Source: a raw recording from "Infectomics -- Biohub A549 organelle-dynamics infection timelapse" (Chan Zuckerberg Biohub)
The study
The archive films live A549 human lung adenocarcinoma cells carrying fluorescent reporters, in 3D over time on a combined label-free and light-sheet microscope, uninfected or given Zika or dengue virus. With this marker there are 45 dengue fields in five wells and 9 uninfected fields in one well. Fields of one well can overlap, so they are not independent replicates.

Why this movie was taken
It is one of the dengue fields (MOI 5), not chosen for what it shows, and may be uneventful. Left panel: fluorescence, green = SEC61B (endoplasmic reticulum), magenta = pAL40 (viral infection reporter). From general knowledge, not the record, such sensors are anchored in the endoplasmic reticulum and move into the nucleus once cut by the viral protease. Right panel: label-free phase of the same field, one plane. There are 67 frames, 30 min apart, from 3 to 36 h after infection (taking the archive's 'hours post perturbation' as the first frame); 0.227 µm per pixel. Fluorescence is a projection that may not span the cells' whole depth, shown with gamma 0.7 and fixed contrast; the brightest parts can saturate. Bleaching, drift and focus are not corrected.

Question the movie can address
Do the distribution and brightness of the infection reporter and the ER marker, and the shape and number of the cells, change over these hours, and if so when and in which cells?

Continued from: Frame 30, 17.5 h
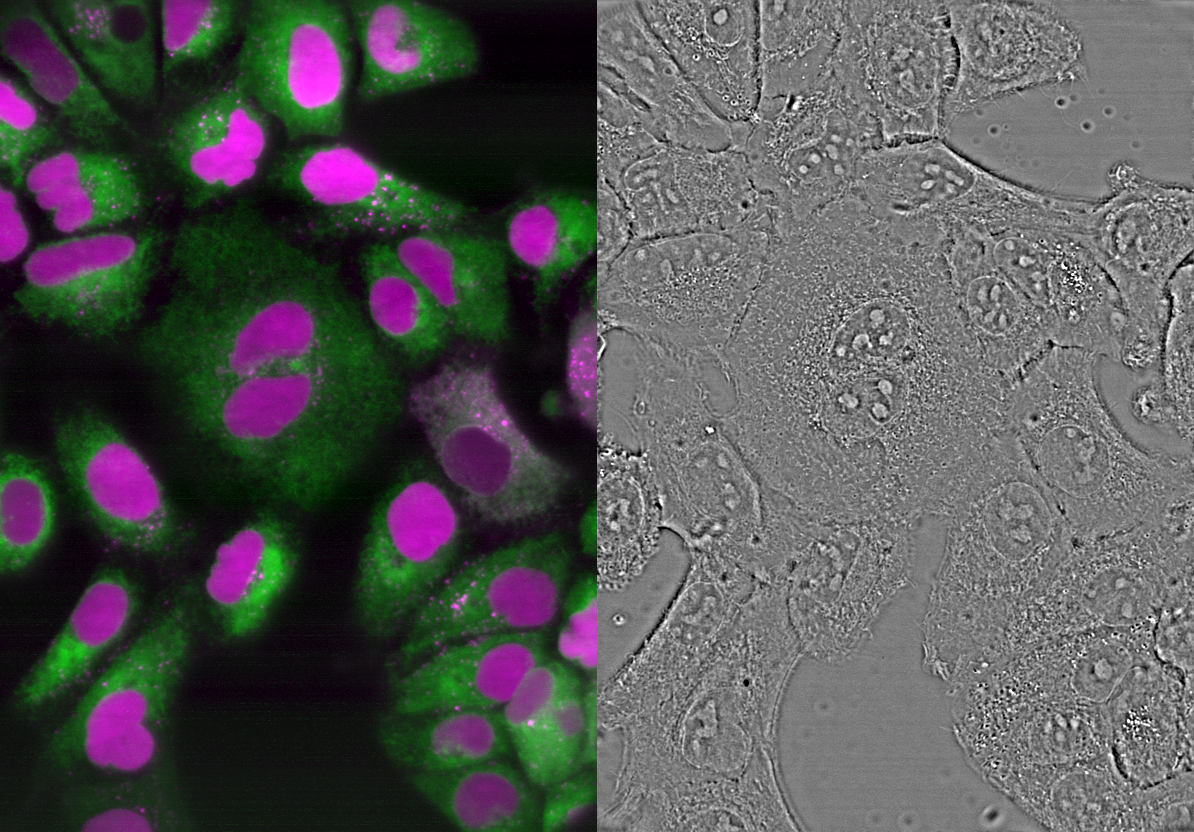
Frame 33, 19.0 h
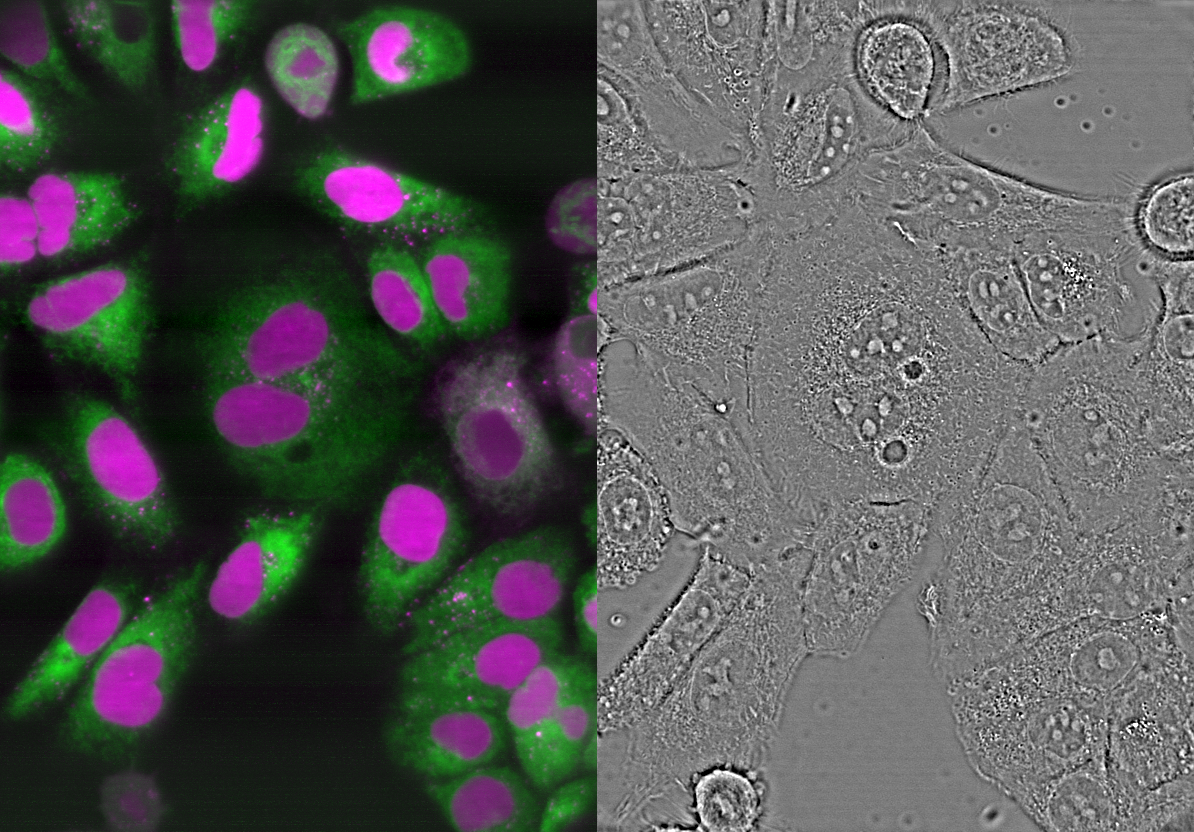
The population keeps dividing while carrying cleaved reporter, and three cells round up within this interval. The top cell beside the crescent-nucleus cell still has a full, elongated nucleus at 18.5 h. By 19 h it is spherical, reporter has spread through its cytoplasm, and SEC61B is excluded from the centre, as expected after envelope opening. The bottom-edge cell loses its nuclear pool by 18.5 h and is round by 19 h, and the slender cell, now at the upper-right edge, follows. Mitosis is likeliest for all three, although no daughters have appeared and early death is not excluded at the field edges.

The hazy cell at the island's upper edge may be starting a late switch: its cytoplasmic haze holds steady, but its nuclear signal has crept up to match it.

The binucleate cell's nuclei hold steady and now nearly touch, with puncta clustered beside their cleft, perhaps around a shared centrosome. Two vacuoles are distinct by 19 h, and the one below the lower nucleus displaces ER. SEC61B also fades from the upper and left periphery, so its ER may be retracting or thinning; a viral cause is unproven.

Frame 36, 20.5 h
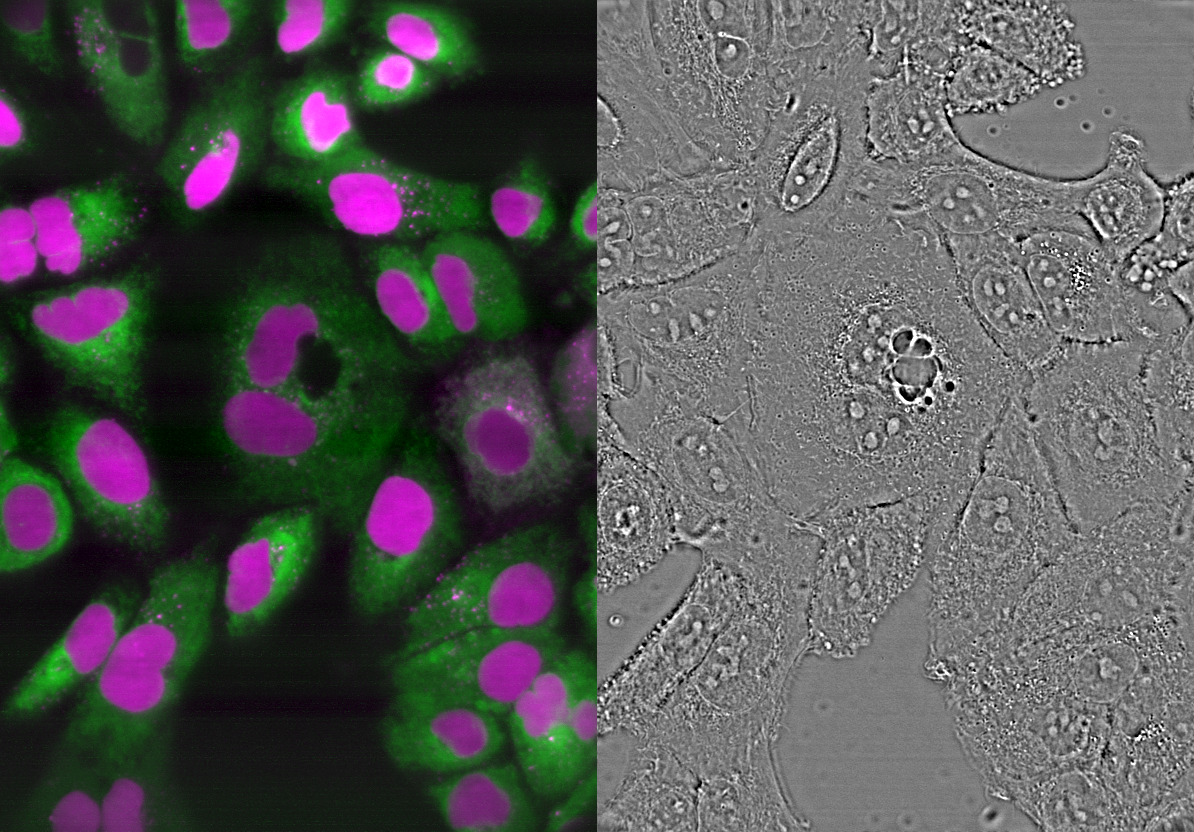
The three cells that rounded by 19 h were dividing, not dying. The top cell and the bottom-edge cell each have two daughters by 19.5 h with reporter back in their nuclei, and the slender cell at the upper-right edge yields one clear positive daughter, with a probable sister at the field edge. The crescent-nucleus cell then repeats the cycle: reporter disperses as it rounds at 19.5 h, and two filled daughters lie there by 20 h. Switched cells are therefore still completing mitosis.

In the binucleate cell, vacuoles swell quickly. Two enlarge by 19.5 h; by 20 h the lower has shrunk while the one beside the nuclear cleft dominates, and by 20.5 h a cluster notches the upper nucleus. They exclude SEC61B and reporter, which suggests fluid-filled macropinosomes or swollen endolysosomes rather than dilated ER. A binucleate cell in an uninfected field grows similar vacuoles beside its nuclei, loses them and survives, so a virus is not needed to make them. The notched nucleus keeps its reporter, so its envelope probably remains intact.

The hazy island-edge cell is only now crossing over: its nucleus, level with the haze until 19.5 h, is slightly brighter by 20.5 h. A top-left nucleus stays dark.

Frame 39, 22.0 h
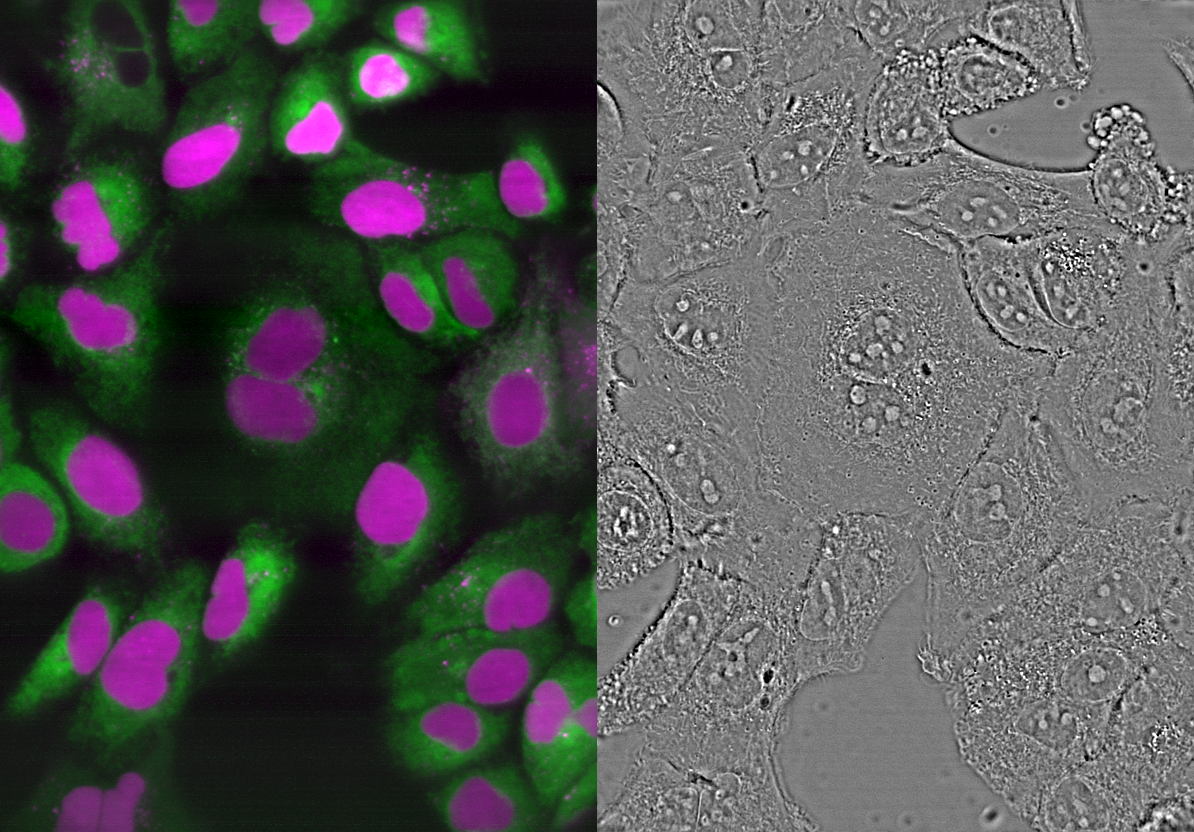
The hazy cell at the island's upper edge finally switches. Its nucleus, about 1.3 times as bright as the haze at 20.5 h, is more than 2.5 times as bright by 22 h, partly because the cytoplasmic reporter thins, which fits late cutting of ER-held sensor. The top-left cell still shows reporter puncta beside dark nuclei. It makes little reporter, so it appears unswitched but is a weak test.

In the binucleate cell, the vacuole cluster largely collapses by 21 h, one vacuole enlarges again by 21.5 h, and by 22 h almost none remains. SEC61B refills the space, and the notched nucleus is smooth by 21 h with its reporter retained. The dent was therefore reversible and the envelope probably held. Such rapid filling and emptying favours macropinosomes or endolysosomes exchanging fluid over lasting viral vacuolation.

Elsewhere a narrow spindle cell flattens and the paired daughters at the left separate. The upper-right free-edge cell carries prominent blebs but keeps a filled nucleus, so early death is not established.

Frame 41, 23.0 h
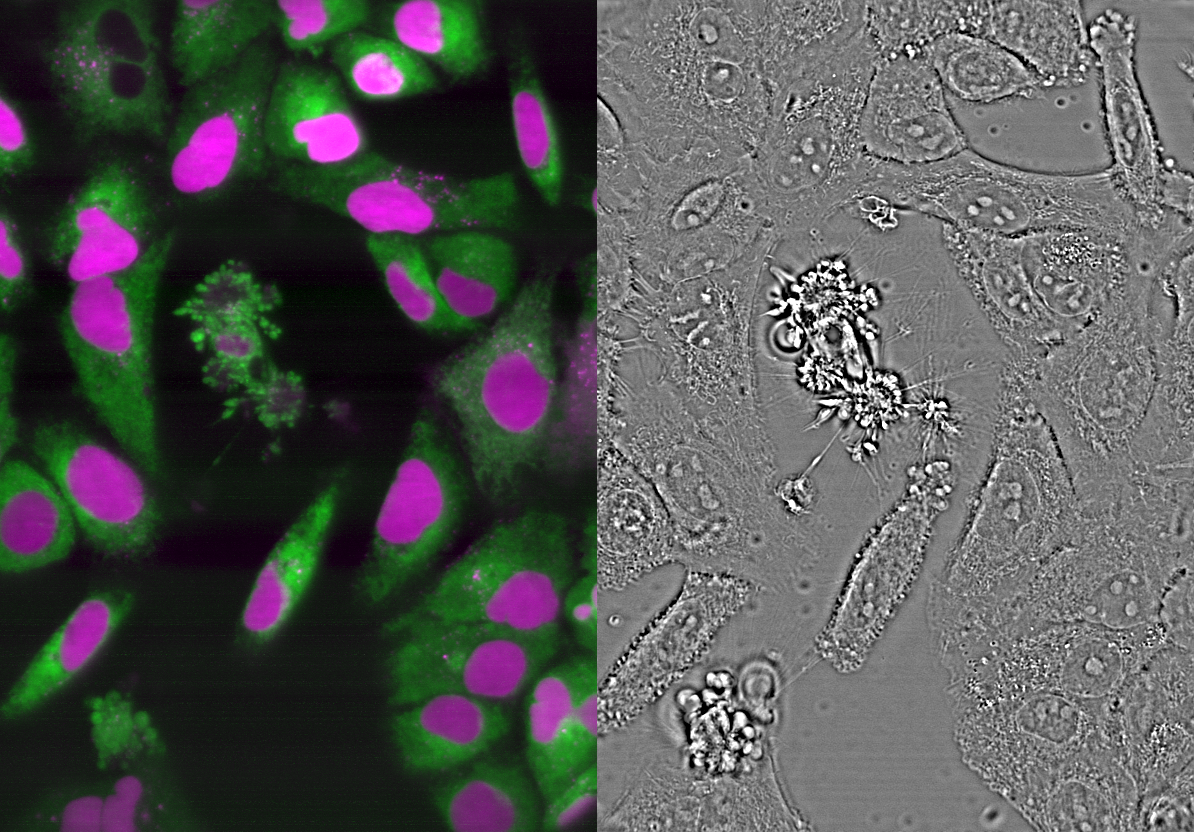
Two reporter-positive cells die abruptly, the first clear deaths here. The binucleate cell is flat and intact at 22 h, but by 22.5 h it has collapsed into a blebbing mass on retraction fibres, and by 23 h it is breaking into SEC61B-bearing fragments. The lobed-nucleus cell beside the lower spindle cell, one of the first to switch, follows between 22.5 and 23 h. Violent blebbing and fragmentation without daughters fit apoptosis, probably driven by caspases and actomyosin, rather than mitosis.

Both dying cells lose most of their nuclear reporter while SEC61B persists in the blebs. This fits leakage of a soluble fragment through failing membranes while membrane-bound protein stays behind, although degradation is possible.

The binucleate cell's earlier vacuoles and ER thinning need not have foretold death, since an uninfected binucleate cell in this dataset vacuolates and dims in SEC61B yet survives. Infection is a plausible cause of death, because no such collapse appears in the two uninfected fields examined, but many brighter switched cells survive, including the blebbing free-edge cell, which elongates. Neighbours reshape around the vacated space. The top-left cell's two nuclei stay dark.

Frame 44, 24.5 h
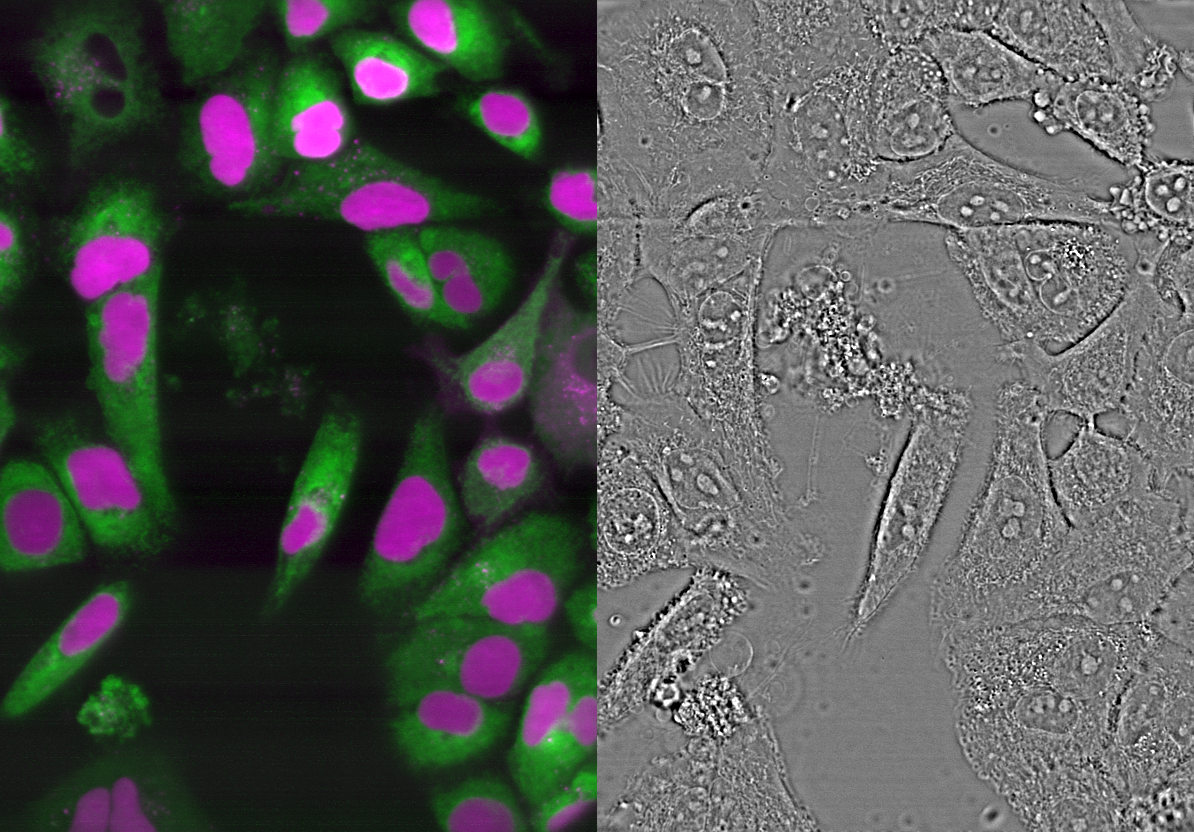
The dying binucleate cell now passes from apoptotic blebbing to loss of membrane integrity. At 23.5 h its fragments still carry bright SEC61B; by 24 h most of that signal is gone and the refractile blebs have become flat, granular debris. Rupture with ER breakdown, as in secondary necrosis, is likely. The second dead cell lags, its compact remnant still SEC61B-positive at 24.5 h with a swollen bleb beside it.

Division continues alongside death, and it is the late-switching hazy cell at the right that divides. Its nucleus, which overtook its haze only at about 20 h, is full at 23.5 h; by 24 h the cell narrows, reporter floods its cytoplasm and SEC61B is excluded from a central patch. By 24.5 h two daughters have refilled nuclei, one already stretched along the old retraction fibre. Protease activity a few hours old therefore does not block mitosis.

In the neighbouring pair, one nucleus becomes deeply two-lobed by 24 h without cell rounding and keeps its reporter, so folding or rotation is likelier than mitosis. The blebbing free-edge cell shortens but survives, and the top-left nuclei stay dark.

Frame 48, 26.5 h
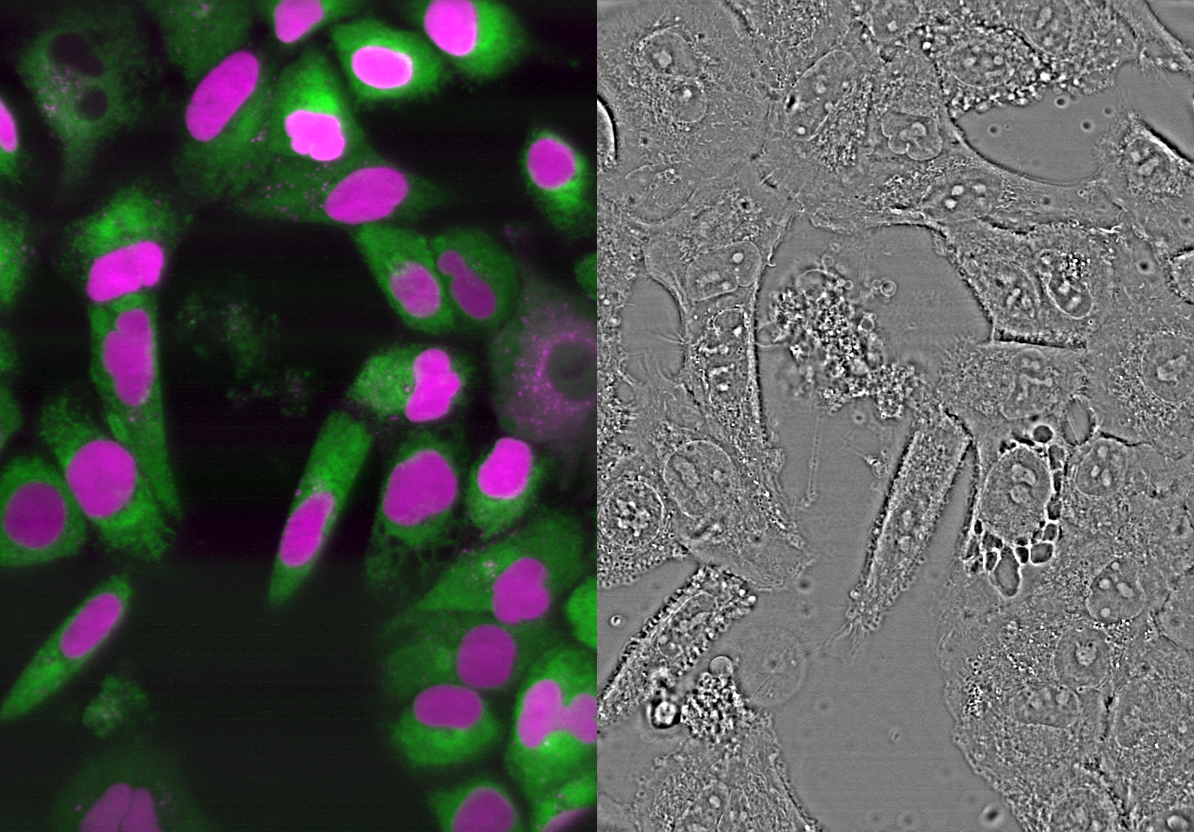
Reporter nuclear import outpaces shape recovery again in the new daughters at the right. Their nuclei, still patchy at 24.5–25 h, become intensely filled by 26–26.5 h as haze clears. The upper daughter fills first, then drops its long tail by 26 h and spreads a short ER-rich front toward the gap, its nucleus becoming lobed.

The switched cell beside the spindle cell develops a new stress-like phenotype: it shortens from 25 h and a chain of clear compartments lines its margin by 25.5–26.5 h, leaving SEC61B in lacy strands. These may be macropinosomes, or holes torn as the edge retracts. Its nucleus keeps its reporter, so death is not established, though the binucleate cell vacuolated before dying.

The blebbing free-edge cell moves, loses its blebs and stays filled, so blebbing was reversible. The second dead remnant loses most SEC61B around 25.5 h, probably rupturing as the first did. The two-lobed nucleus becomes a joined dumbbell, supporting folding. A flat right-edge cell with puncta and a dark nucleus joins the top-left cell as non-switched.

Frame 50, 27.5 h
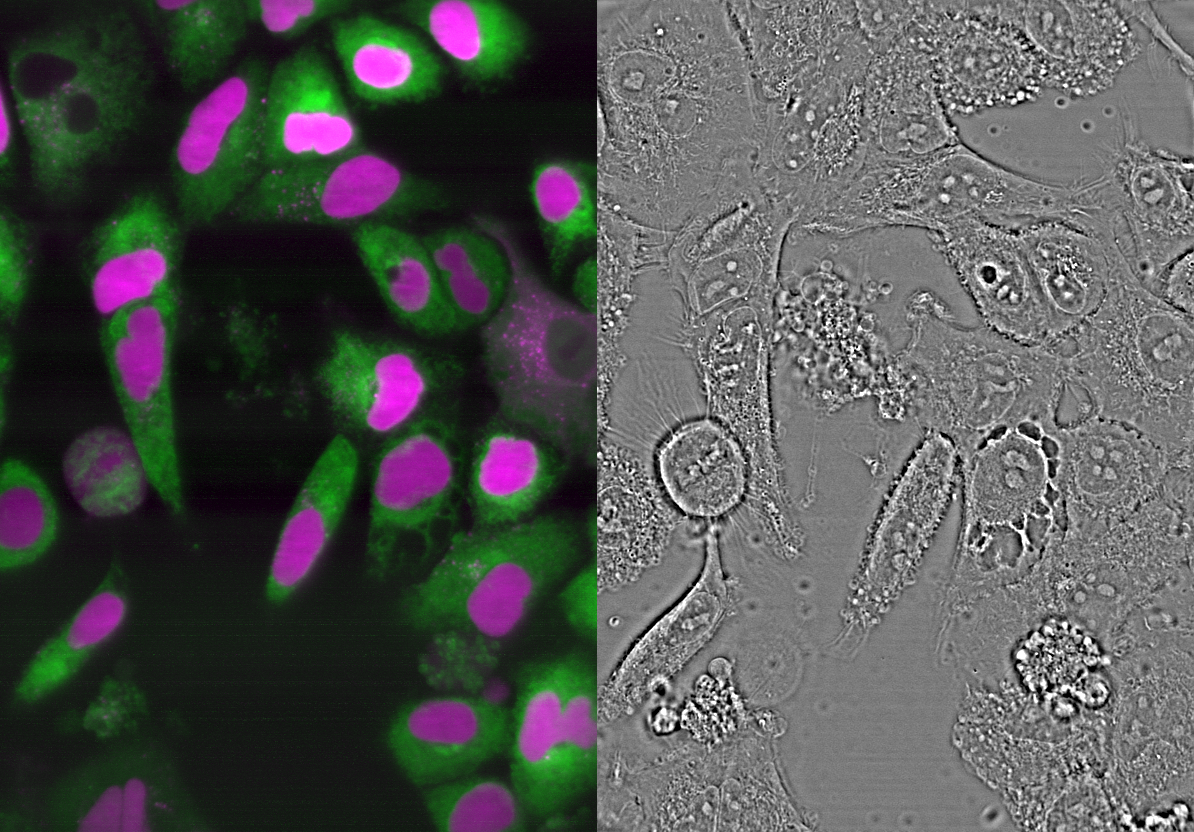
Death and division again run side by side among switched cells. In the lower-right island, a cell that is flat with a filled nucleus at 27 h is by 27.5 h a blebbing cluster that keeps SEC61B but has lost most of its reporter, apart from a small body beside it. This third clear death repeats the abrupt, probably apoptotic pattern, and refractile blebs at the bottom-right edge may be a fourth.

The left cell with the large filled nucleus, still flat at 27 h, is spherical on retraction fibres by 27.5 h. A bar across its middle looks like a metaphase plate, with ER excluded from the central zone and reporter dispersed.

In the pair beside the gap, the left cell gains a vacuole that notches its nucleus by 27 h, excluding both markers. The vacuolated cell still retains its nuclear reporter, so vacuolation has not led to prompt death. The top-left and right-edge nuclei remain dark.

